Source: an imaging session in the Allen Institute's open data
# The inputs of one visual cortex neuron keep their tuning and shift their timing together

When stripes drift across a mouse's view, about half of the glutamate inputs recorded on this neuron pulse once for each passing stripe, for at least one direction of motion. Over twenty minutes the pulses slid earlier and later, sometimes by more than a tenth of a second, and they slid together on dendrites on different parts of the tree. When they ran late for one direction of motion, they ran early for the opposite direction. The simplest explanation is that the eye had moved. No eye recording is available to confirm it, yet the synapses of one cell appear to hold a record of where it was pointing.

The same inputs hardly changed in which stripes they preferred. Two pairs of them behaved like twin contacts from a single axon, and about one input in seven signalled that the stripes had gone. The slow calcium signal of the cell body showed little of this detail. It partly followed the overall amount of input, and its response faded to about a fifth during the session.

## The cell and the experiment

An excitatory neuron in the upper layers of visual cortex receives thousands of excitatory synapses, mostly on dendritic spines. They come from neighbouring cells, deeper layers, other cortical areas and the thalamus. Each can release glutamate when its axon fires, and the neuron turns these many messages into one train of spikes.

This neuron lay roughly 105 µm deep in the visual cortex of a four-month-old male mouse. Its depth and spiny dendrites suggest a pyramidal cell near the top of layer 2/3. It carried a green glutamate sensor, iGluSnFR4f, which is sensitive enough to report release at individual synapses (Nature Methods, 2025, PMC12904790). A red calcium sensor, jRGECO1a, gave an indirect measure of firing at the cell body. A fast two-photon microscope followed both in two planes about 13 µm apart.

The recording covers 195 release sites, nearly all on twelve stretches of dendrite within about 110 µm of the cell body. They are called inputs here, although a site need not be exactly one synapse. The head-fixed mouse viewed full-field gratings drifting in eight directions, 50 times each, for two seconds with one-second blanks between. The stripes repeated every 25 degrees of visual angle and passed twice a second. There was no task, and no record of running, pupil or eye position is available. All measurements below come from this one cell in one session.

## The inputs cover every direction, and their average favours none

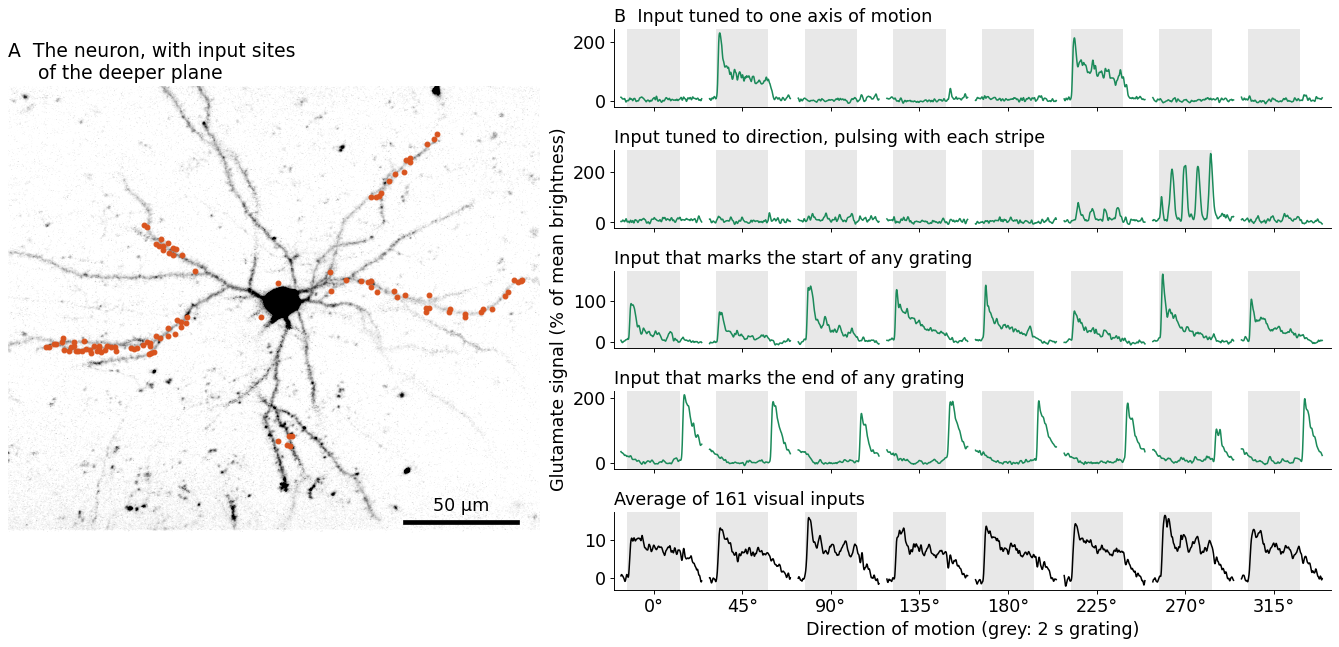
The figure shows the neuron, four of its inputs and the average of all its visual inputs. Compared with the preceding blank, gratings raised glutamate at 125 of the 195 sites and lowered it at 22. Nearly half of the lowered sites also responded when a grating ended, which inflates their level in the blank. At 130 sites glutamate during the grating depended on direction, and 161 sites (83%) were visual in at least one of these ways. Most of the remainder were dim, so they may have been missed and need not have been silent.

A few inputs were very selective, like the first two shown. Most were modestly so. Direction accounted for a median 11% of the variation between single responses at tuned sites, and for more than 30% at only 18. Each of the eight directions was the favourite of between 9 and 20 inputs, no different from an even spread.

The pattern across the inputs identified the direction of 92% of held-out gratings, where chance is 12.5%. Their average identified only about 17%. The strongest direction evoked just 1.3 times the average glutamate response of the weakest, a difference within chance. The neuron therefore receives nearly complete information about direction, which plain addition would largely discard. The probable reason is that it samples axons from cells of all preferences, which are intermingled in mouse visual cortex.

## Different inputs mark the start, the course and the end of a stimulus

Average glutamate reached half its peak 95 ms after a grating appeared and later sagged to 55% of that peak. Calcium in the cell body reached half its peak at 265 ms, a delay that includes the slowness of the calcium signal.

The inputs arrived in a repeatable order. Among 85 with clear rises, the median time to half peak was 120 ms, and the middle 80% ranged from about 70 to 240 ms. Their order in alternate sets of trials correlated at 0.81, and the median was the same in both planes. Of the 125 excited inputs, 53 weakened during a grating and 19 grew stronger. Direction could already be identified on 49% of trials from the first 150 ms.

Another set spoke when the grating vanished. At 28 sites, 14% of the total, glutamate then rose above both its level during the grating and its level before the grating began. These rises reached half their peak a median 135 ms after the stripes disappeared. They occurred on eight of the twelve stretches, and 16 of the 28 appeared after all eight directions. The fourth input in the figure is the strongest case, nearly silent during every grating and bursting afterwards. The cell body showed no matching rise, and its calcium simply continued to fall.

The axons behind these signals may rebound from inhibition, or may prefer a uniform screen. A change in screen brightness could also contribute. In any case the neuron is told about the end of a stimulus and does not visibly relay it, probably because its more numerous grating-driven inputs are withdrawing at the same time.

## The pulses shift together, as if the eye had moved

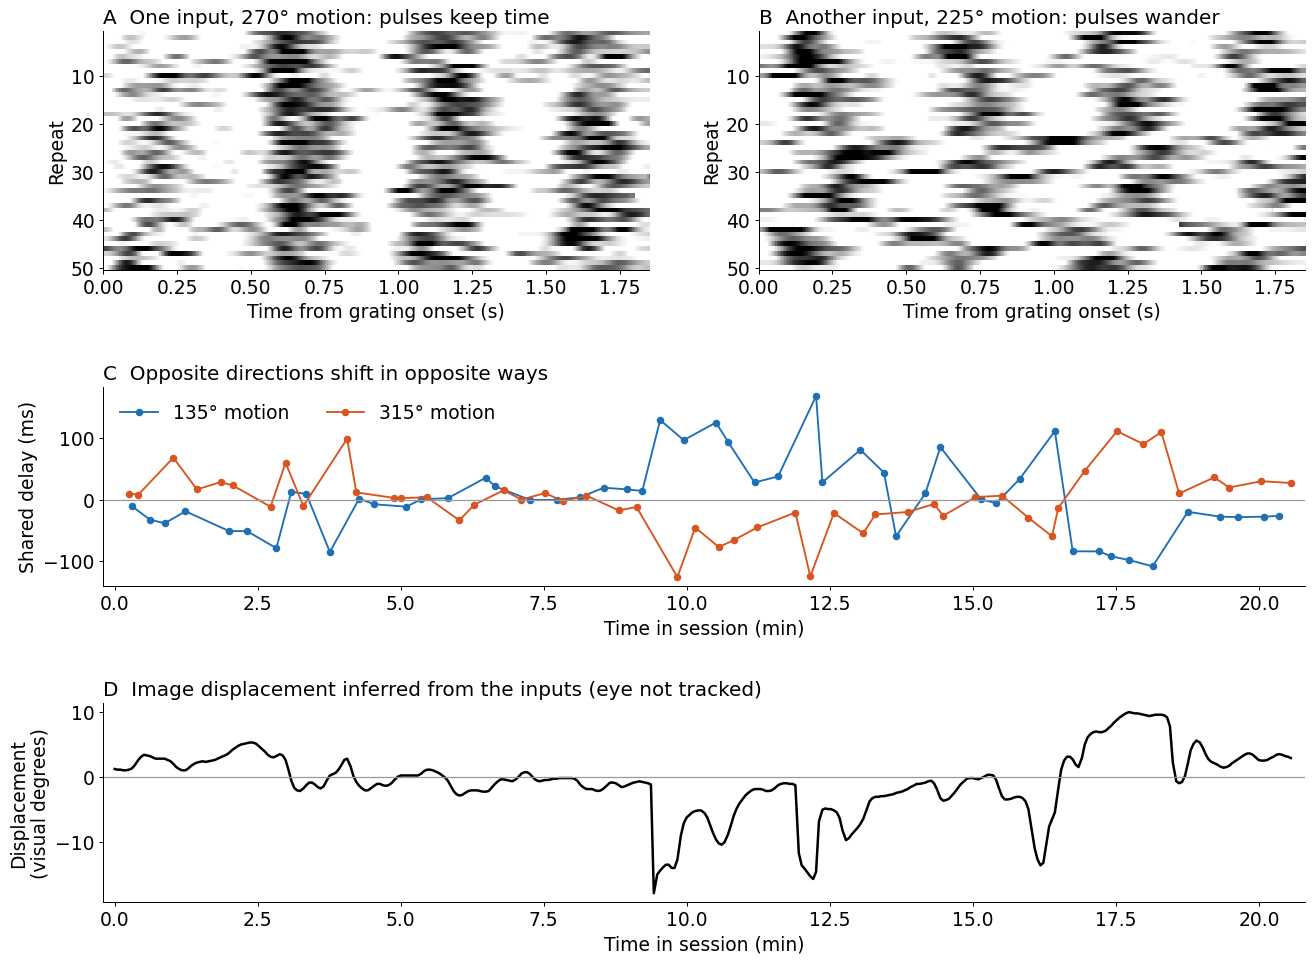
Ninety-nine inputs pulsed in step with the stripes for at least one direction. No more than eight did so at neighbouring rhythms that the stimulus did not contain. Such pulsing is expected from a presynaptic cell that responds to light or dark at a particular place on the retina. Different inputs peaked at different moments of the cycle. For the four directions with the clearest pulsing, about 70 to 75% of the rhythm cancelled when the pulsing inputs were added.

Their timing was far steadier for some directions than for others (panels A and B). For motion at 90° and 270°, the delay shared by the inputs varied between repeats with a standard deviation of 22 ms. On the two diagonals it varied by 54 and 94 ms. For motion at 0° and 180° it varied by roughly 80 ms, the least certain figure because the pulses there were weak. The two imaging planes, which hold separate sets of synapses, reported similar shifts, with a correlation of 0.70.

The sign of the shifts points to their cause. A faulty clock or a general slowing of the brain would delay all directions alike. Instead, opposite directions shifted in opposite ways (panel C), with correlations from −0.38 to −0.79 across the four opposing pairs. The initial response to a grating also stayed put, at 90 to 100 ms in every fifth of the session. Movement of the brain under the microscope has no obvious way to produce this pattern.

A displaced retinal image does produce it. If a receptive field moves to the right, rightward stripes reach it later and leftward stripes reach it sooner, while stripes moving up or down are unaffected. At this grating speed, one degree of displacement is worth 20 ms. A single displacement along the 0°–180° axis, estimated only from gratings of other directions shown just before and after, predicted 48% of the shared timing variation. With the trials shifted out of register, it never predicted more than 12%. The best-fitting axis was tilted by 10 to 20°.

The inferred image position stayed within two to three degrees of centre for half the session, and between −10 and +8 degrees for nine-tenths of it (panel D). Three times it swung roughly 15 degrees to the same side. Twice it then crept back over a minute or two, and the third time it crossed to about 10 degrees on the other side. Jumps that large are uncertain, because a repeating pattern looks the same after a full cycle. Other work shows that head-fixed mice make rapid, mainly horizontal eye movements of 10 to 20 degrees (Meyer and colleagues, 2020, PMC7284311). If 0° denotes horizontal drift, as is conventional, both the axis and the size fit.

Eye movement remains an inference, and it does not explain everything. The two planes agreed poorly for 180° motion (0.12). Even within single trials, the rhythm had 2.4 times more power on the 90°–270° axis than on the 0°–180° axis, although five strong inputs supplied most of that excess. Still, allowing for the inferred displacement nearly doubled the power of the average rhythm at 45° and 225°. Much of what looks like imprecise synaptic timing is probably an accurate report of an image that has moved.

## Neighbours are mostly unrelated, but two separated pairs behave like twins

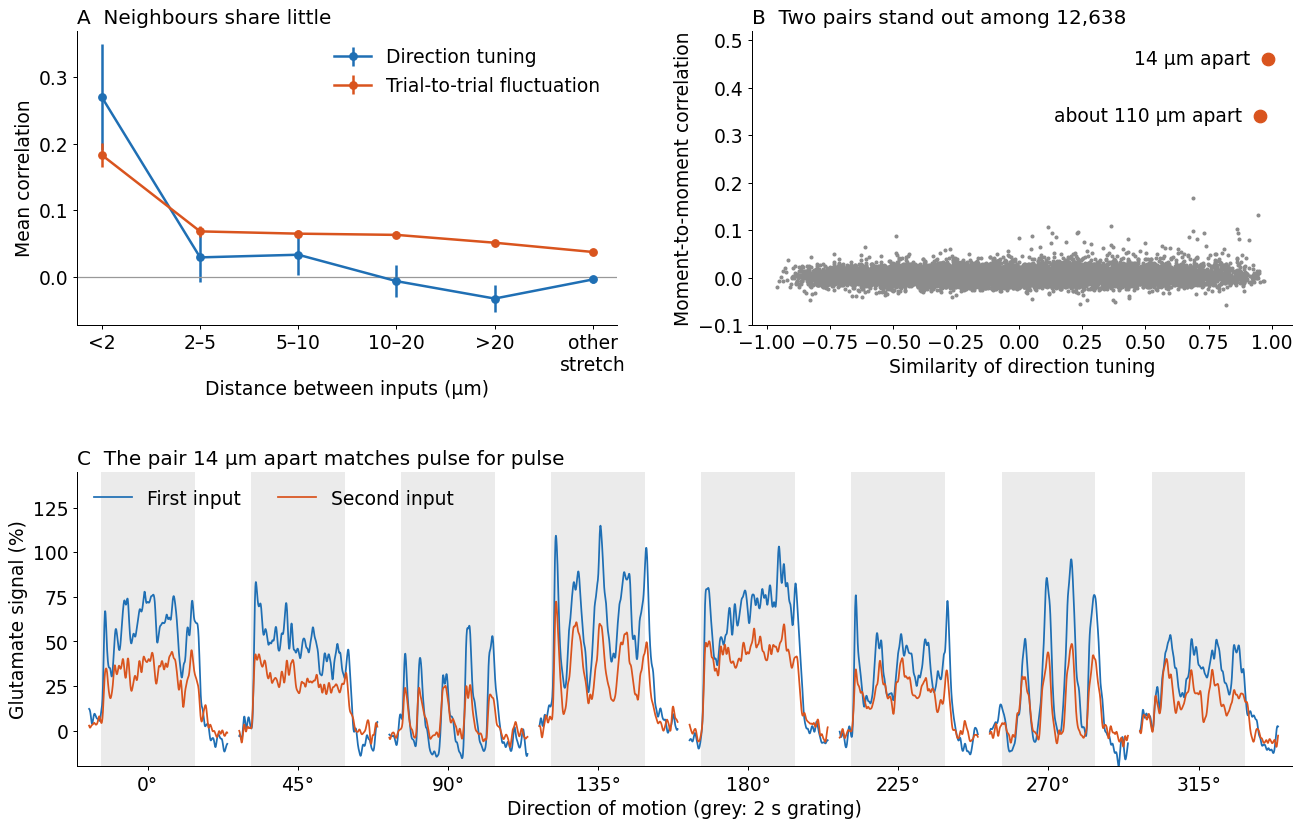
An input's position said almost nothing about its preferred direction (panel A). The tuning of inputs 2 to 10 µm apart correlated at 0.03 on average, not reliably above chance, and that of inputs on different stretches at zero. Only sites closer than 2 µm were alike (0.27, 28 pairs). At that range, shared light or spreading glutamate is a sufficient explanation. This agrees with earlier findings that neighbouring synapses share orientation preference in ferret but not in mouse visual cortex (summarised by Kirchner and Gjorgjieva, 2021, PMC8239006). In those studies, neighbours in the mouse instead had overlapping receptive fields, which were not mapped here.

Trial-to-trial fluctuations were slightly more alike within a stretch than between stretches, 0.06 against 0.04, even beyond 2 µm. That could reflect weak grouping of related axons, or local optical effects.

Two pairs broke the pattern (panel B). Among 12,638 pairs of visual inputs more than 5 µm apart, the typical correlation of moment-to-moment fluctuations, beyond the average stimulus response, was 0.004. These two pairs reached 0.46 and 0.34, and they stood out in both halves of the session. The next best reached about 0.2 and may be a third, weaker case.

The first pair lay 14 µm apart on one stretch. Their tuning correlated at 0.98, and they matched even in which directions made them pulse and which made them release steadily (panel C). They also fluctuated together during half a minute of recording before any grating appeared (0.52). Other sites nearby did not join in, apart from a weak echo at one immediate neighbour, which argues against tissue movement or a spreading cloud of glutamate.

The second pair lay about 110 µm apart, on opposite sides of the cell body and in different planes, so it cannot be one synapse seen twice. Its tuning correlated at 0.95. Its coupling before the gratings began was weak (0.11), which makes it the less certain case.

Each pair is probably one axon contacting the neuron twice, although two tightly synchronised presynaptic cells would look similar. Electron microscopy finds that about 11% of connections between layer 2/3 pyramidal cells use more than one synapse, with the contacts sometimes over 100 µm apart (Dorkenwald and colleagues, 2022, PMC9704804). The two pairs found here are likely an undercount, since only a small part of the tree was seen and unreliable release would hide others.

## The cell body partly follows the amount of input but has its own preference

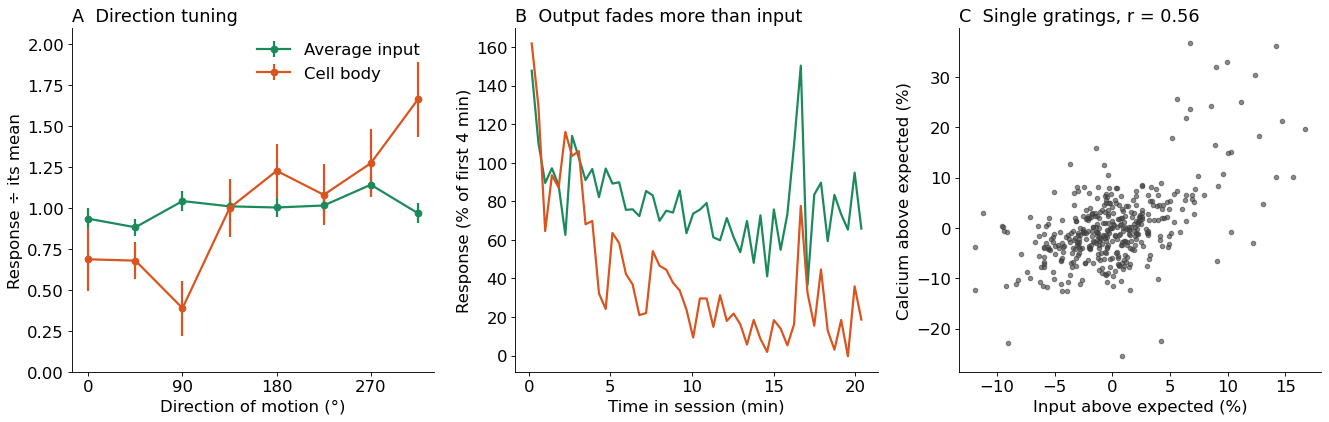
The cell body was broadly tuned (panel A). Its calcium signal rose by 8.9% for motion at 315° and by 2.1% for motion at 90°, and its tuning repeated across alternate sets of trials (0.85). The average input was too flat to account for this preference. About nine-tenths of the cell body's tuning remained after allowing for the average input on each trial. The two tuning curves correlated at about 0.3 over the session and 0.6 in its first half, both within chance for eight directions. Of the 130 tuned inputs, 76 leaned towards the cell body's tuning and 54 leaned away, at most a slight bias.

The preference probably arises from something this average leaves out. Candidates include the unrecorded synapses, inhibition, and unequal synaptic strengths, because glutamate reports what is released and not how much current it produces.

From one grating to the next, however, the average input was a partial guide (panel C). When the inputs released more than usual for that direction and that point in the session, the cell body also gave more calcium, with a correlation of 0.56. Out-of-register trials never exceeded 0.19. Each plane alone did nearly as well (0.51 and 0.53), and weighting the inputs individually improved the prediction only to 0.61. The link leaned on occasional surges, and fell to about 0.35 without the 20 gratings that brought the most glutamate.

That so small a sample predicts the cell body's signal suggests a fluctuation shared by much of the surrounding network. Arousal is a plausible source, since it shifts membrane potential across visual cortex (Shimaoka and colleagues, 2018, PMC5883328). One hint is that imaging frames were lost, probably because the mouse moved, around 8 of those 20 gratings but only 9% of the rest. A common optical artefact is unlikely to be the whole story. The correlation remained 0.52 on gratings without such losses, and 0.50 after allowing for green brightness changes at the cell body. Slow fluctuations in glutamate also led those in calcium by about 125 ms, as expected of an input.

Two observations limit a causal reading. A small, fast part of the shared fluctuation was simultaneous, so some optical coupling probably exists. Also, the largest calcium signal of the session came in the first seconds of imaging, before any grating, while the sampled glutamate was near its resting level.

## The calcium response fades while the inputs hold their preferences

The cell body's response averaged 12.9% in the first four minutes and about 2.5% in the last eight, a fall to 19% of its starting size (panel B). Its direction preference was clear in the first half of the session and undetectable in the second. Over the same period the glutamate response fell only to 73%, measured relative to each site's slowly fading brightness, or to 52% in raw light.

The inputs kept their preferences. For the 113 that were tuned in the first half, preferred orientation differed by a median 7.8° in the second half. Interleaved trials, which leave no room for drift, differed by 6.4°. The pattern of input from the first four minutes identified direction on 90% of trials in the next four minutes and still on 79% in the last four.

A spike threshold could turn a modest loss of drive into a large loss of firing, as the mouse settled or the circuit adapted to repetition. The sensor is a serious rival explanation, because resting red fluorescence fell by 35%. This sensor bleached little at cell bodies in its original tests, but with long expression it collects in poorly responsive deposits (Dana and colleagues, 2016, PMC4846379). Their glow could dilute the signal as working sensor fades.

Bleaching alone fits badly with a brief episode near the seventeenth minute, when the glutamate response surged and the calcium response returned to nearly 80% of its early level. Frame losses peaked then too, at 6 to 9% against under 2% overall, so the mouse was probably moving and aroused. Calcium rose as much on the gratings of that episode that lost no frames. A real decline and some loss of sensor signal probably both occurred.

## What this neuron suggests

Three properties of this cell's input behaved differently. Which direction each synapse preferred was individual, stable and almost unrelated to its position. When it released glutamate within the stripe cycle shifted in concert with other synapses, probably with gaze. How much the synapses released had a shared component that rose and fell, and the cell body partly followed it. One guess is that pooling inputs that peak at different moments gives the neuron a drive that changes little when the eye moves. Recording the eye, the spikes and more of the dendritic tree together would test it.

